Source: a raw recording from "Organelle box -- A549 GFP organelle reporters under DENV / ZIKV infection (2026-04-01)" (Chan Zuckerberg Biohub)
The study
Live human lung adenocarcinoma cells (A549), each well carrying one GFP-tagged organelle marker, were imaged every 6 h on a spinning-disk confocal, uninfected or after adding dengue or Zika virus. With this marker the archive has 17 dengue, 16 Zika and 6 uninfected fields.

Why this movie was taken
It is one field of a systematic collection following organelles and cell shape during infection, not chosen for any event. Dengue virus was added to this well (B4); dose not given. Left: GFP-TOMM20, mitochondrial outer membrane, a maximum projection that may not span the whole cell depth, shown with gamma 0.7; the brightest parts can saturate. Right: label-free phase, one plane, reconstructed from brightfield. Four frames, at 0, 6, 12 and 18 h after the first; filming began a few hours after virus was added. 0.352 µm per pixel. No channel reports which cells are infected. Cells can move, divide or detach unseen between frames. Bleaching, drift and focus are uncorrected. The two uninfected movies listed lack GFP, so they offer only a phase comparison.

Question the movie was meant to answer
Do the mitochondrial network, cell shape or cell number change over 18 h in a dengue-treated well, and if so, in which cells and when?

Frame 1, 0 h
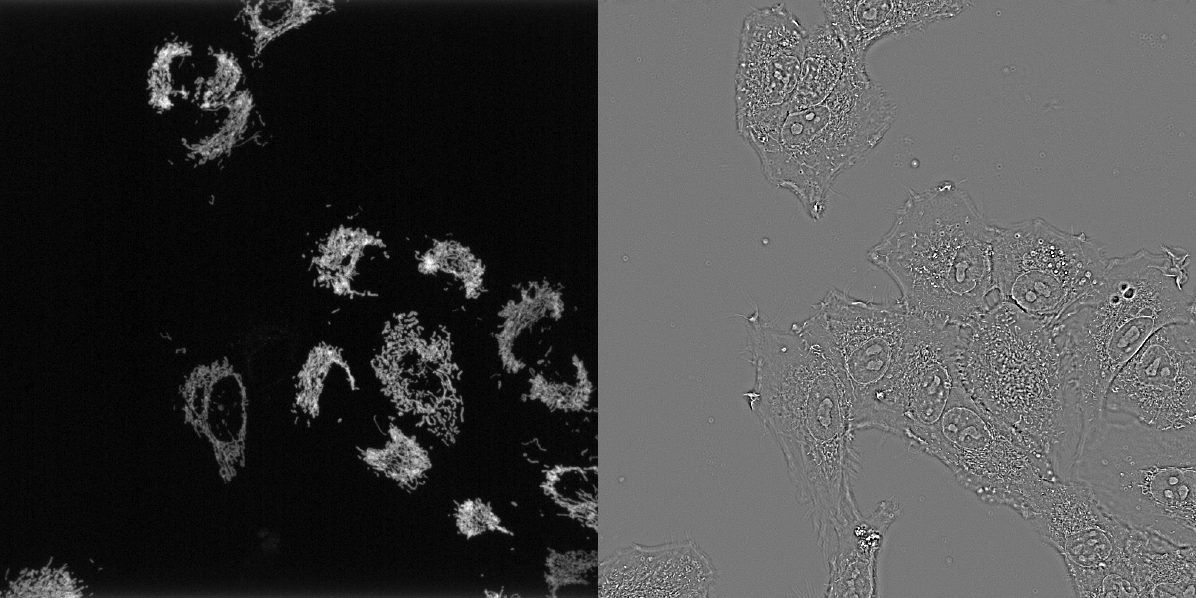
A549 cells are flat epithelial cells that adjust their mitochondria by fusion (mitofusins, OPA1) and fission (DRP1), and move them along microtubules. GFP-TOMM20, part of the outer-membrane protein import machinery, outlines these organelles but does not report their membrane potential or respiration. Dengue virus replicates on remodelled ER membranes, which contact mitochondria. In other work, its NS4B protein favoured elongation by reducing DRP1 activity, while its protease cleaved mitofusins and favoured fragmentation, so either direction is plausible here. Infection is not reported, so no cell can be called infected.

A few hours after virus addition, the cells look healthy: they are spread and adherent in loose islands, with intact nuclei, clear nucleoli and thin lamellar edges. Most gather dense, thread-like mitochondria into a crescent or cap beside the nucleus, leaving the thin periphery nearly empty. TOMM20 signal varies between cells, probably reflecting reporter expression. One large cell in the central island differs: its mitochondria are shorter, separate and dispersed in a broad ring, and phase shows a granular body without a distinct nuclear outline. It may be preparing for mitosis, when DRP1 normally drives fission; stress, early infection or a nucleus outside the phase plane remain alternatives. This diversity is the baseline for judging later change.

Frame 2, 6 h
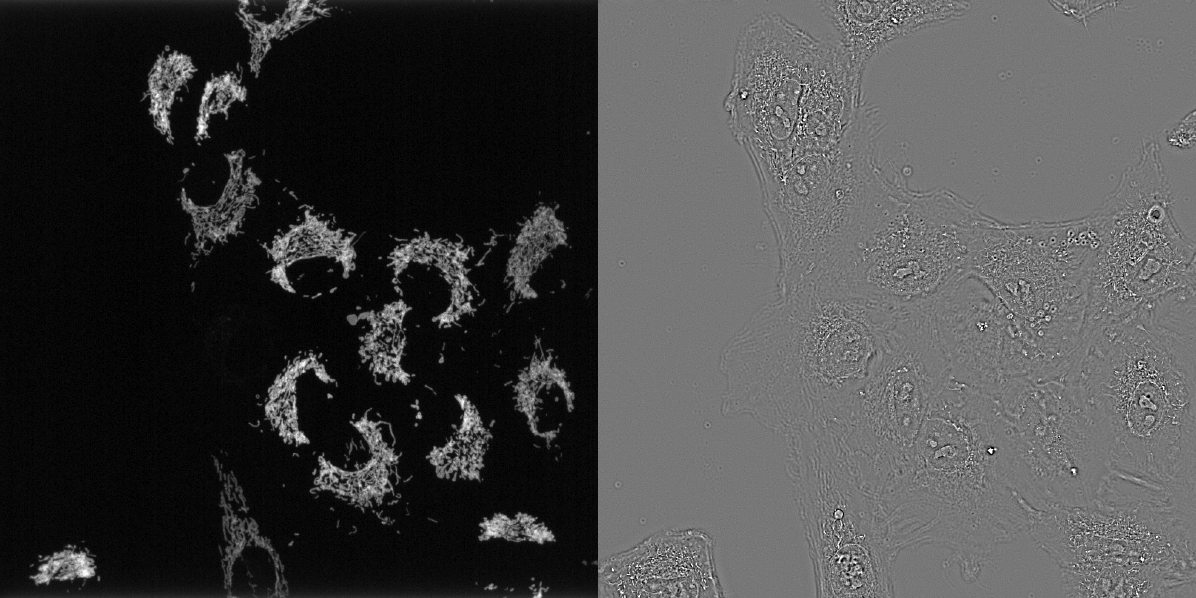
The large central cell has probably divided. Where its ring of short, dispersed mitochondria lay, two smaller cells now each hold a compact cap, and their mitochondria are still stubbier than those of most neighbours. The two caps carry nearly equal amounts of TOMM20, together slightly more than the large cell had, as expected if daughters share the organelles evenly. This favours the pre-mitotic reading in the first note: DRP1-driven fission prepares mitochondria for sharing, and fusion rebuilds threads afterward. Mitosis itself fell between frames, so rearrangement of migrating neighbours is not excluded. One cap carries a swollen, rounded TOMM20-positive body, possibly a local sign of stress.

A second cell is probably entering mitosis. The dimly labelled cell has apparently migrated about 50 µm along the island's edge and elongated, and its nucleus has swapped its nucleolus for coarse, clumped chromatin inside a smooth outline, as in prophase. Its mitochondria are still long threads around the nucleus, so fission has not yet visibly begun there.

The epithelial cells have also spread: the upper group now meets the central island and a smooth, arched edge bounds the gap. Most other cells keep thread-like networks beside their nuclei, with no widespread fragmentation, hyperelongation, rounding or detachment. Any dengue effect is therefore not apparent yet; replication could be under way without altering mitochondrial shape, or few cells may be infected.

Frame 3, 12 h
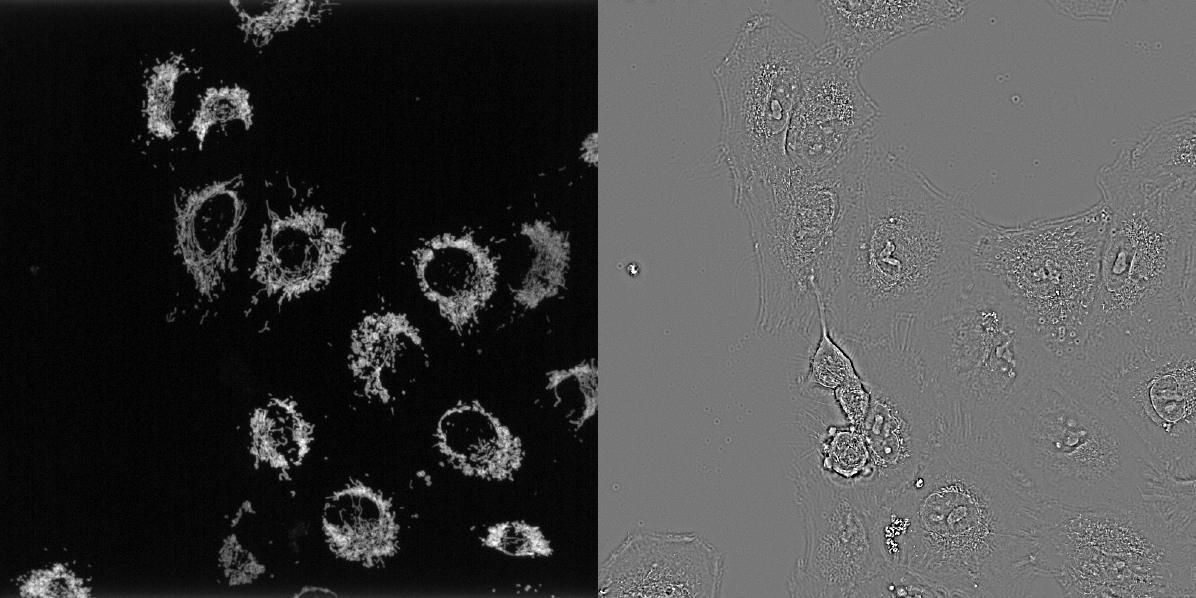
Many cells have redistributed their mitochondria from a one-sided cap to a ring: in 10 of 13 cells they now surround at least three quarters of the nucleus, against 4 of 12 at 6 h. This suggests altered microtubule-based transport, less front-rear polarity as the island becomes more crowded, or preparation for division. In several central cells TOMM20 outlines short, rounded or clumped mitochondria, probably reflecting more fission, less fusion or swelling, whereas an upper-left cell keeps long threads, so the response is uneven. The central cell that carried the swollen body still has stubby, clumped mitochondria and has not rebuilt threads, so slow recovery after division or stress are both possible.

The dim cell with clumped chromatin has probably divided. The cell now in its place is smaller, has an interphase nucleus and holds about half the TOMM20 it had at 0 h, and an equally dim crescent, perhaps its sister, shows at the field border.

A nearly unlabelled cell at the island's left edge has lost its broad lamella. Two or three rounded bodies occupy that site, the lowest round and blebbing, the upper ones tapered and tethered to a neighbour. Rounding for division, with daughters still joined and anchored by retraction fibres, would give this picture, and so would detachment or early death. An uninfected field also contained rounded pairs and a tethered, shrunken body, so these shapes are no signature of dengue.

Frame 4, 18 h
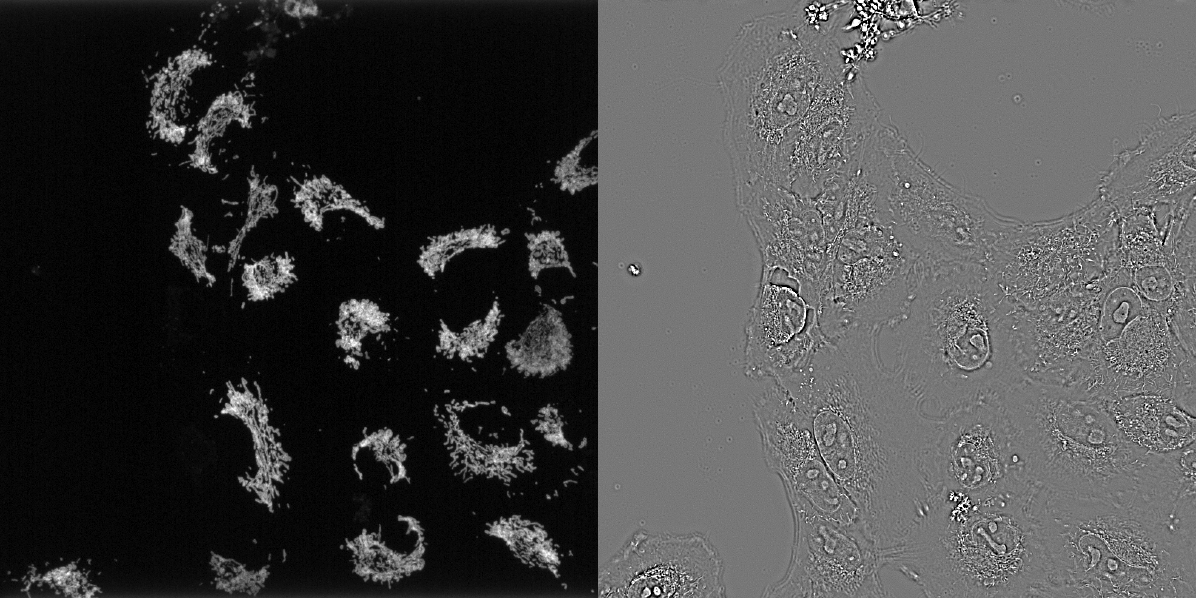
The culture is still growing while its mitochondria keep remodelling. Where three cells stood at 12 h, with mitochondria encircling their nuclei, pairs of smaller caps now lie close together, probably daughters of divisions missed between frames. Each pair shares its TOMM20 almost evenly, and together holds 12 to 25% more than the cell it replaced, as expected for even inheritance plus growth. A fourth ringed cell, near the lower border, may also have divided, but less evenly: a small new cell lies beside it with nearly 40% of their joint signal. Some of the rings may therefore have been pre-mitotic. Several other cells have returned to one-sided caps, and one at the left edge carries long, parallel threads, so the shift toward rings and short mitochondria was not a lasting, field-wide response. The central cell with clumped mitochondria is an exception: they now occupy about a quarter less area, although its total signal has hardly changed and its nucleus is intact.

At the left edge, two almost unlabelled cells with intact nuclei and the same faint TOMM20 trace occupy the border, one spread and one still partly raised. The rounded bodies therefore probably divided and re-spread, though migration could also have replaced them. The topmost cell has probably died, leaving refractile, blebbed fragments and faint TOMM20 remnants. One death amid continued proliferation does not show a dengue effect without infection markers or matched controls; refractile debris also appeared in an uninfected field.

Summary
A549 cells shape mitochondria by fusion and fission, position them along microtubules and share them between daughters at division. GFP-TOMM20 outlines these organelles but does not report their function. At 0 h, most spread cells held thread-like mitochondria in a cap beside the nucleus, while one large cell had short, dispersed mitochondria. By 6 h two smaller cells with nearly equal TOMM20 occupied its place, probably its daughters; the dim cell showed prophase-like chromatin, and the islands had spread and joined. At 12 h, mitochondria encircled the nucleus in most cells and were short or clumped in several, the dim cell had probably divided, and unlabelled cells at the left edge had rounded up. By 18 h, three ringed cells, perhaps four, had apparently given way to pairs, caps had returned in many cells, and the left border was again occupied by cells with intact nuclei. One central cell stayed clumped, and the topmost cell probably died between 12 and 18 h. Overall, changes tied to proliferation and migration dominated over damage.

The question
Partly. Mitochondria did change: they surrounded at least three quarters of the nucleus in 4 of 12 scored cells at 0 and 6 h, 10 of 13 at 12 h and 4 of 15 at 18 h, so the rings were transient; only the central cell stayed clumped. Shape changed through spreading from 0 to 6 h, rounding at the left edge at 12 h, and probable death of the topmost cell at 18 h. Living labelled cells rose from roughly 15 or 16 in the first two frames to about 20 at 18 h, through probable divisions plus some entry at the borders. The movie cannot attribute any of this to dengue: infected cells are unmarked, there is no matched GFP control, and filming missed the first hours. An uninfected field also showed rounded pairs, a tethered, shrunken body and refractile debris.

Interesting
First, ringed mitochondria may often precede division: the large cell at 0 h, the dim prophase-like cell at 6 h and three or four ringed cells at 12 h were each followed by probable daughters. The dim cell kept long threads around its condensing chromatin, as did one ringed cell at 12 h, so encirclement may come before fission. Other ringed cells did not obviously divide, so confidence is moderate. A cell-cycle reporter (FUCCI) imaged every 10 minutes would test it.

Second, the probable sister cells diverged although they received nearly equal TOMM20: one carried a swollen TOMM20 body at 6 h and stayed clumped, while the other formed a ring of short mitochondria at 12 h and had rebuilt threads by 18 h. Unequal inheritance of damaged mitochondria, or infection of only one sister, are guesses; confidence is low because parentage is inferred. Lineage tracking with a membrane-potential dye and end-point dsRNA staining would help.

Third, a smooth, arched edge bounded the upper gap from 6 to 18 h, and the visible gap shrank only about 10%. Tension in a multicellular actomyosin cable could balance spreading; the shape is clear, the mechanism uncertain. Actin and myosin imaging with laser cutting would test it.

